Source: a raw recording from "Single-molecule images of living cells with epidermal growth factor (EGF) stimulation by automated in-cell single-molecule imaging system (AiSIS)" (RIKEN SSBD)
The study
Serum-starved CHO-K1 (Chinese hamster ovary) cells expressing human EGF receptor tagged with GFP were found, focused and imaged automatically in 96-well plates, and a robot added EGF or mock solution. The deposit has one short movie per well, imaged in sequence on one day (inferred from file names); 33 wells are available here.

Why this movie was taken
It is one well of that automated series, not chosen for what it shows. Grey is EGFR-GFP (inferred) in the basal membrane, seen by TIRF with 488 nm light. A diffraction-limited spot can be one receptor, a cluster or unresolved neighbours. One field, 37 µm across (0.072 µm per pixel); 100 consecutive frames, 33 ms apart, 0 to 3.3 s. EGF dose or mock, and time since addition, are unknown; 'AD' in the file name may mean after addition. No addition is recorded during the movie. Scaled to 8 bits (brightest spots may be clipped; brightness not comparable between movies), lightly smoothed, fixed contrast, no time binning or photobleaching correction.

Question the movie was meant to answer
How are EGFR-GFP spots distributed at the basal membrane, and how do their positions and brightness behave over 3.3 s?

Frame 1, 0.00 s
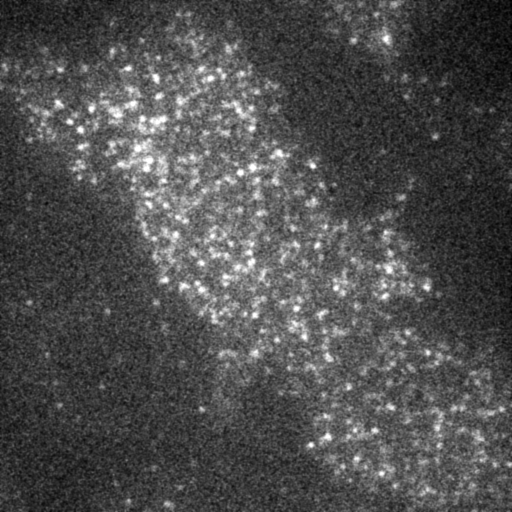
CHO cells are holding human EGFR-GFP in the plasma membrane pressed against the glass, where TIRF excites only the lowest hundred or so nanometres. EGFR is a single-pass receptor tyrosine kinase. From other work, it diffuses as monomers and some preformed dimers; EGF favours dimers and larger clusters, activates the kinase by trans-phosphorylation, slows receptor movement and promotes clathrin-mediated uptake. CHO cells have little or no EGFR of their own, so the tagged receptor probably dominates any response. The next 3.3 s can test how freely receptors move and whether spots keep their brightness, but are too short to follow internalisation through.

At this moment the receptors are spread across the whole adherent footprint of one elongated cell, with what is probably a second cell adjoining its lower end and part of another at the top. Hundreds of spots sit on a diffuse haze, probably unresolved or fast-moving receptors plus some out-of-plane fluorescence. Spots differ widely in brightness, and the brightest gather toward the cell's upper-left part and along some margins; these could be clusters, receptors in endocytic pits, or crowded neighbours. The few spots on bare glass are probably membrane remnants or adsorbed material. A single frame cannot show whether EGF has bound.

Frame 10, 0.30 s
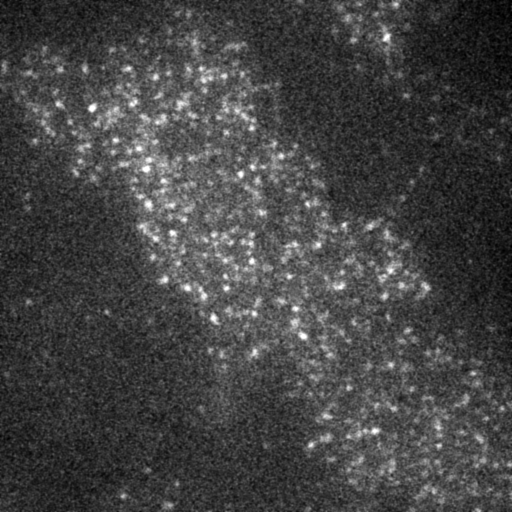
The receptors are showing two kinds of behaviour within 0.3 s, and the held kind is common. Of the brightest quarter of spots in the cells, about seven in ten still have a spot within 0.2 µm, where crowding alone would give fewer than one in ten; these include spots along the main cell's left margin, near the middle of its footprint and the brightest in the upper neighbour. Among the dimmest quarter only about one in five is matched, so these shift, fade or appear while the cell outline stays put. Free EGFR in CHO cells would move about 0.35 to 0.7 µm in this time (diffusion values in PMC6650801), close to the spacing here, so individual identities are uncertain. The persistent spots are probably receptors held in clusters, clathrin-coated pits or cytoskeletal corrals. Other tracking work finds EGFR switching between free, confined and immobile states within about a second, with immobile receptors tending to gather in coated pits even without ligand (PMC4648588), so persistence does not show that EGF has bound.

The haze and many spots in the main cell also dim progressively, by roughly a sixth above the bare-glass level, and the crowded upper-left group stands out less. GFP bleaching under continuous excitation is the likeliest cause; internalisation would be too slow to dim the whole footprint this quickly.

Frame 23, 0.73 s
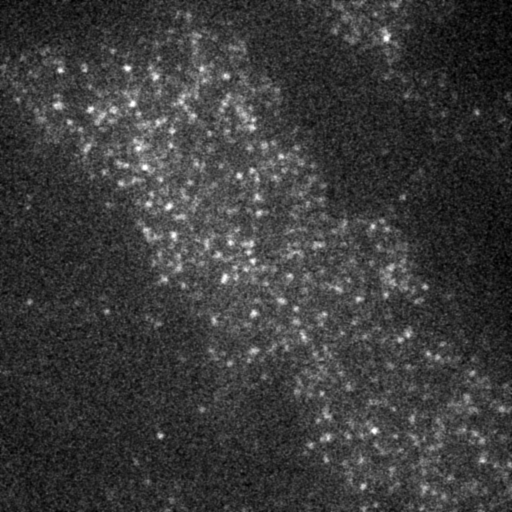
A subset of receptors stays confined while the rest keeps exchanging. The bright spots in the middle of the footprint, on the left side and in the upper neighbour, plus one in the lower cell, still lie within about 0.2 µm of their positions at 0.30 s. Freely diffusing EGFR would typically move about 0.6 µm in this time, so these are more likely tethered, perhaps in pits or clusters, than chance reappearances.

Confinement does not guarantee lasting signal, though. Along the lower left margin, several bright spots hold for a few frames, then weaken, mostly by 0.60 to 0.73 s, through bleaching or release. The haze also falls gradually across the footprint, which supports bleaching.

Near the lower middle of the main cell, a mobile receptor spot meets a held one. The pair starts about 0.85 µm apart at 0.30 s; the upper spot barely moves while the lower approaches over about 0.3 s, and by 0.63 to 0.67 s they form one elongated patch, its two parts about 0.2 to 0.3 µm apart, that lasts to 0.73 s. The mobile receptor was probably caught at or beside the same confining site; this does not demonstrate dimerisation. Nothing here reveals EGF binding.

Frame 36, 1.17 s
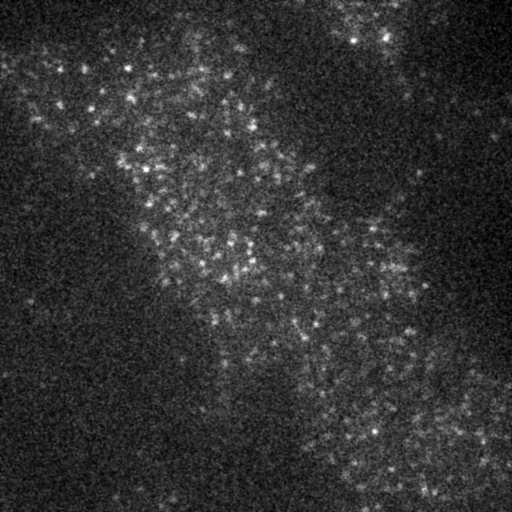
The receptors continue to divide into a held subset and a faster-exchanging majority, and some held sites now change brightness without moving. One spot near the middle of the main cell strengthens by 0.87 to 0.93 s, then fades by 1.10 s, all within about 0.2 µm. A second receptor probably entered the same spot, then left or bleached, though a chance overlap or GFP blinking would look the same. A left-margin site similarly strengthens around 0.93 to 1.03 s and is weak by 1.17 s. The close pair in the lower middle of the main cell stays together as an elongated patch.

Other sites persist throughout, including a bright one farther up the left margin, several in the upper-left part and one in the lower cell, which favours confinement in pits or clusters. In the upper neighbour, a second bright spot stands out from 1.13 to 1.17 s, too briefly to identify.

The crowded upper-left group thins further while the cell outline stays put, as continued bleaching would predict. A lone spot on bare glass, first bright at 0.73 s, is lost by about 0.87 s; it was probably a fluorescent molecule or fragment that touched the glass briefly, then left or bleached, not receptor in the cell. EGF binding remains undetermined.

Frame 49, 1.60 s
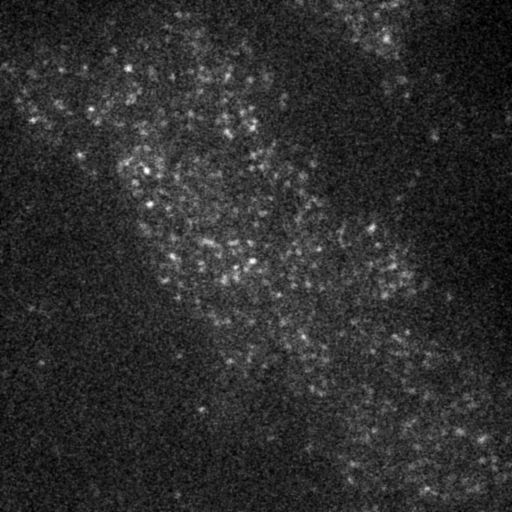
The held subset is losing signal site by site, while a core of receptors stays confined. The lower cell's bright spot, a persistent site in earlier notes, drops abruptly after about 1.23 s and again around 1.43 to 1.50 s, ending weak but still in place within roughly 0.15 µm at 1.60 s. Losing signal in stages while holding position suggests several GFP-tagged receptors at one site bleaching or leaving in turn. A left-margin site that was weak at 1.17 s regains signal from about 1.27 to 1.50 s, then fades again; blinking, or loss and recapture of receptors, could explain it.

Two brighter left-margin sites, one in the middle of the cell and two in the upper-left part remain within roughly 0.1 µm of their positions at 1.17 s, which strengthens the case for tethering in pits or clusters. Around the upper of these margin sites, separate spots give way to a hazy patch 2 to 3 µm wide, perhaps mobile, unresolved receptors or membrane shifting relative to the glass.

The upper neighbour's second bright spot has faded by about 1.33 s, so it was transient. EGF binding remains undetermined.

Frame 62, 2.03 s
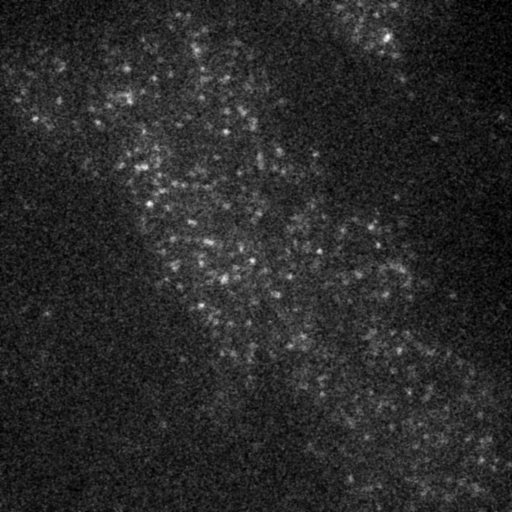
The held receptors are separating into firmly anchored and more loosely confined groups. The lower bright left-margin site stays within about 0.1 µm, and so do the mid-cell site and a spot in the upper part of the main cell. The upper left-margin site instead shifts about 0.2 to 0.3 µm, mostly by 1.80 s, then dims and looks like a close pair by 2.03 s. Because its neighbour, about 2.5 µm away, does not move, stage drift is ruled out; slow corral movement, local membrane movement or a changing mix of unresolved receptors could explain it. The surrounding hazy patch also thins into separate spots, so it was transient.

Bleaching or release continues to thin the held set: the lower cell's weakened site holds to about 1.70 s, then goes dark by 1.77 s, while an upper-left site fades and another dims in place. Gain also occurs, as a weak upper-left site brightens around 1.90 s and stays bright to 2.03 s, probably through receptors arriving or crowding together. None of this distinguishes EGF-bound from unbound receptors.

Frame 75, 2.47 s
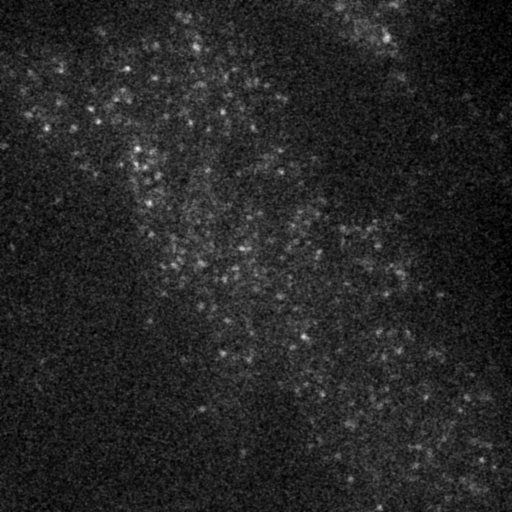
Confined receptors are now persisting, releasing or bleaching largely independently of one another. The lower left-margin site and a spot right of mid-cell stay within about 0.1 µm throughout, though the latter weakens late. The upper left-margin site alternates between one spot and a close pair, which favours a changing mix of unresolved receptors over one slowly moving corral.

About 1.2 µm above it, a site that held a bright spot early in the movie and again at 1.87 s, but was weak at 2.03 s, strengthens at the same place and is bright from about 2.30 to 2.47 s. Receptors probably return to a standing trap, such as a pit or corral, though GFP recovering from a dark state would look alike.

Below mid-cell, a spot stays put until 2.33 s, then lies about 0.25 µm away and dims, perhaps as a receptor escapes confinement; replacement by another receptor is possible. The mid-cell site, bright since the start, loses about half its signal between 2.03 and 2.10 s and is almost dark by 2.37 s, and the held spot in the upper main cell is largely lost after 2.27 s, consistent with receptors bleaching or leaving one at a time. EGF binding remains undetermined.

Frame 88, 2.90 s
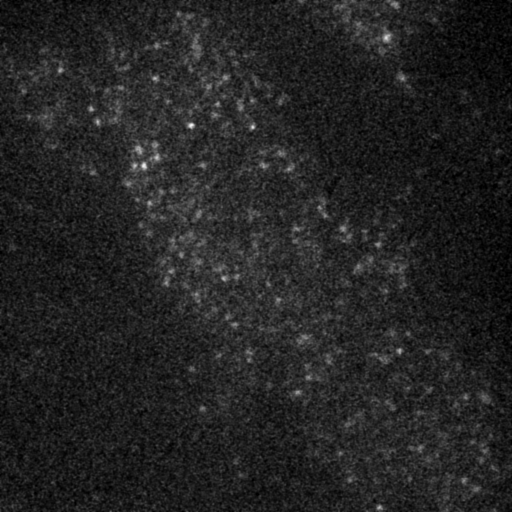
The held receptors are still turning over site by site, and one steady anchor is losing brightness without losing its place. The lower left-margin site stays bright to about 2.60 s, then dims in place to a modest spot by 2.83 to 2.90 s, which favours bleaching of some of its receptors, though partial release is possible. A bright spot below and right of mid-cell likewise lasts to about 2.70 s and ends as a faint patch.

At the upper left margin, one position about 0.65 µm from its former partner stays bright throughout, while the partner fades and is seen again at 2.90 s. This fits separate receptors at neighbouring fixed sites. The recurrent site above them weakens around 2.53 to 2.60 s, then recovers at the same place, again suggesting blinking or a vacant pit or corral refilled by another receptor.

Two spots farther up the main cell hold within about 0.1 to 0.2 µm; both look brighter at 2.90 s, too briefly to call recruitment. EGF binding remains undetermined.

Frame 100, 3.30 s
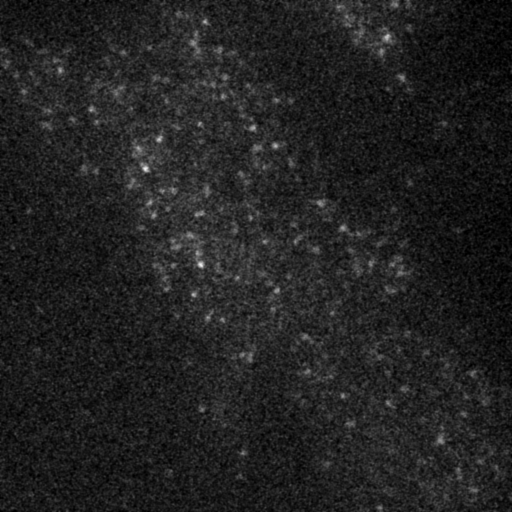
The receptors finish as they began, with held sites among faster-exchanging neighbours, but occupancy at those sites is proving intermittent. The lower left-margin site remains a modest spot within about 0.1 to 0.2 µm through 3.30 s; partial bleaching or changing occupancy would fit. The site below and right of mid-cell, faint at 2.90 s, is bright again at the same place by 3.13 to 3.17 s, then weakens once more.

The bright upper left-margin site is lost by 2.97 s, then becomes bright again at 3.23 to 3.30 s about 0.3 µm away, favouring new arrivals or blinking over one steadily anchored receptor. Of the two brighter spots farther up the main cell, one vanishes by 3.03 s while the other persists but dimmer, so neither showed sustained recruitment.

Nearer mid-cell, a spot strengthens from 3.03 s at a place occupied several times before, most brightly near 2.13 s, and stays within about 0.3 µm; receptors have probably been caught again at a standing site. The upper neighbour's brightest site also persists. Confinement is well supported, but its cause and EGF binding remain undetermined.

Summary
CHO cells spread EGFR-GFP across their adherent membrane, where receptors move within the plane and are often held, probably by pits, clusters or cytoskeletal corrals. At 0.00 s, hundreds of spots lay on a haze, the bright signal most crowded in the main cell's upper left. By 0.30 s, receptors showed two behaviours: most of the brighter spots held position, while the dimmer ones mostly exchanged. By 0.63 to 0.67 s a mobile spot had approached a held one and stayed beside it. From 0.73 to 2.03 s, the held set thinned as sites dimmed in place, some in stages, though others brightened briefly. From 2.03 to 3.30 s, sites gained and lost signal independently, several refilling at the same place. The lower left-margin site kept its place to the end, though dimmer.

The main and lower cells also lost more than half of their signal above bare glass while outlines stayed put, best explained by GFP bleaching; bulk internalisation would be too slow. Nothing shows EGF binding, dimerisation or completed uptake.

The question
Partly answered. Distribution is clear at 0.00 s: receptors cover the footprint unevenly, with bright signal densest at the upper left. Position is partly quantified: of the brightest quarter of spots, about 64% have a match within 0.2 µm after 0.3 s, 45% after 1 s and 30% after 3.2 s, against 7 to 10% expected by chance. About 45 sites hold a spot within 0.15 µm in at least 70% of frames, where crowding predicts about one. That supports confined and more mobile populations, but crowding prevents secure tracking, so true fractions and diffusion coefficients remain unmeasured. Brightness falls overall, yet the longest-held spots keep nearly all their contrast for about 0.7 s, and individual sites can then lose signal abruptly, as expected if few GFPs sit at each. Clipping may hide early losses at the brightest spots, and blinking, exchange and unresolved neighbours prevent receptor counting. EGFR is held in coated pits without ligand too (PMC4648588), so without dose, addition time or a comparison well, no behaviour can be assigned to EGF.

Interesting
1. Sites are reused. Spots return after gaps at the upper left-margin site, at the site about 1.2 µm above it and at one nearer mid-cell. Across all recurrent positions, a gap of about 0.3 s or more followed by return is roughly ten times commoner than at shifted positions. A pit or corral may recapture receptors, or GFP may blink. Good confidence in recurrence, low in mechanism. Image with clathrin and a blink-resistant label, using fixed cells as control.

2. The upper neighbour's brightest site stays bright to the end, but that cell's whole footprint also dims less, keeping about 60% of its signal above bare glass against 30 to 45% elsewhere. Slower bleaching under weaker illumination near the field edge probably explains at least part of it; resupply is not needed. Photobleach the site alone and measure recovery, after mapping illumination.

3. One spot outside the main footprint, below the main cell, stays put from 0.00 to 3.30 s, unlike a spot on bare glass that flashed for only about 0.1 s. It could be receptor in a membrane remnant left by the cell, or adsorbed fluorescence. Position is confident, identity uncertain. Test with a membrane dye and GFP-negative cells.

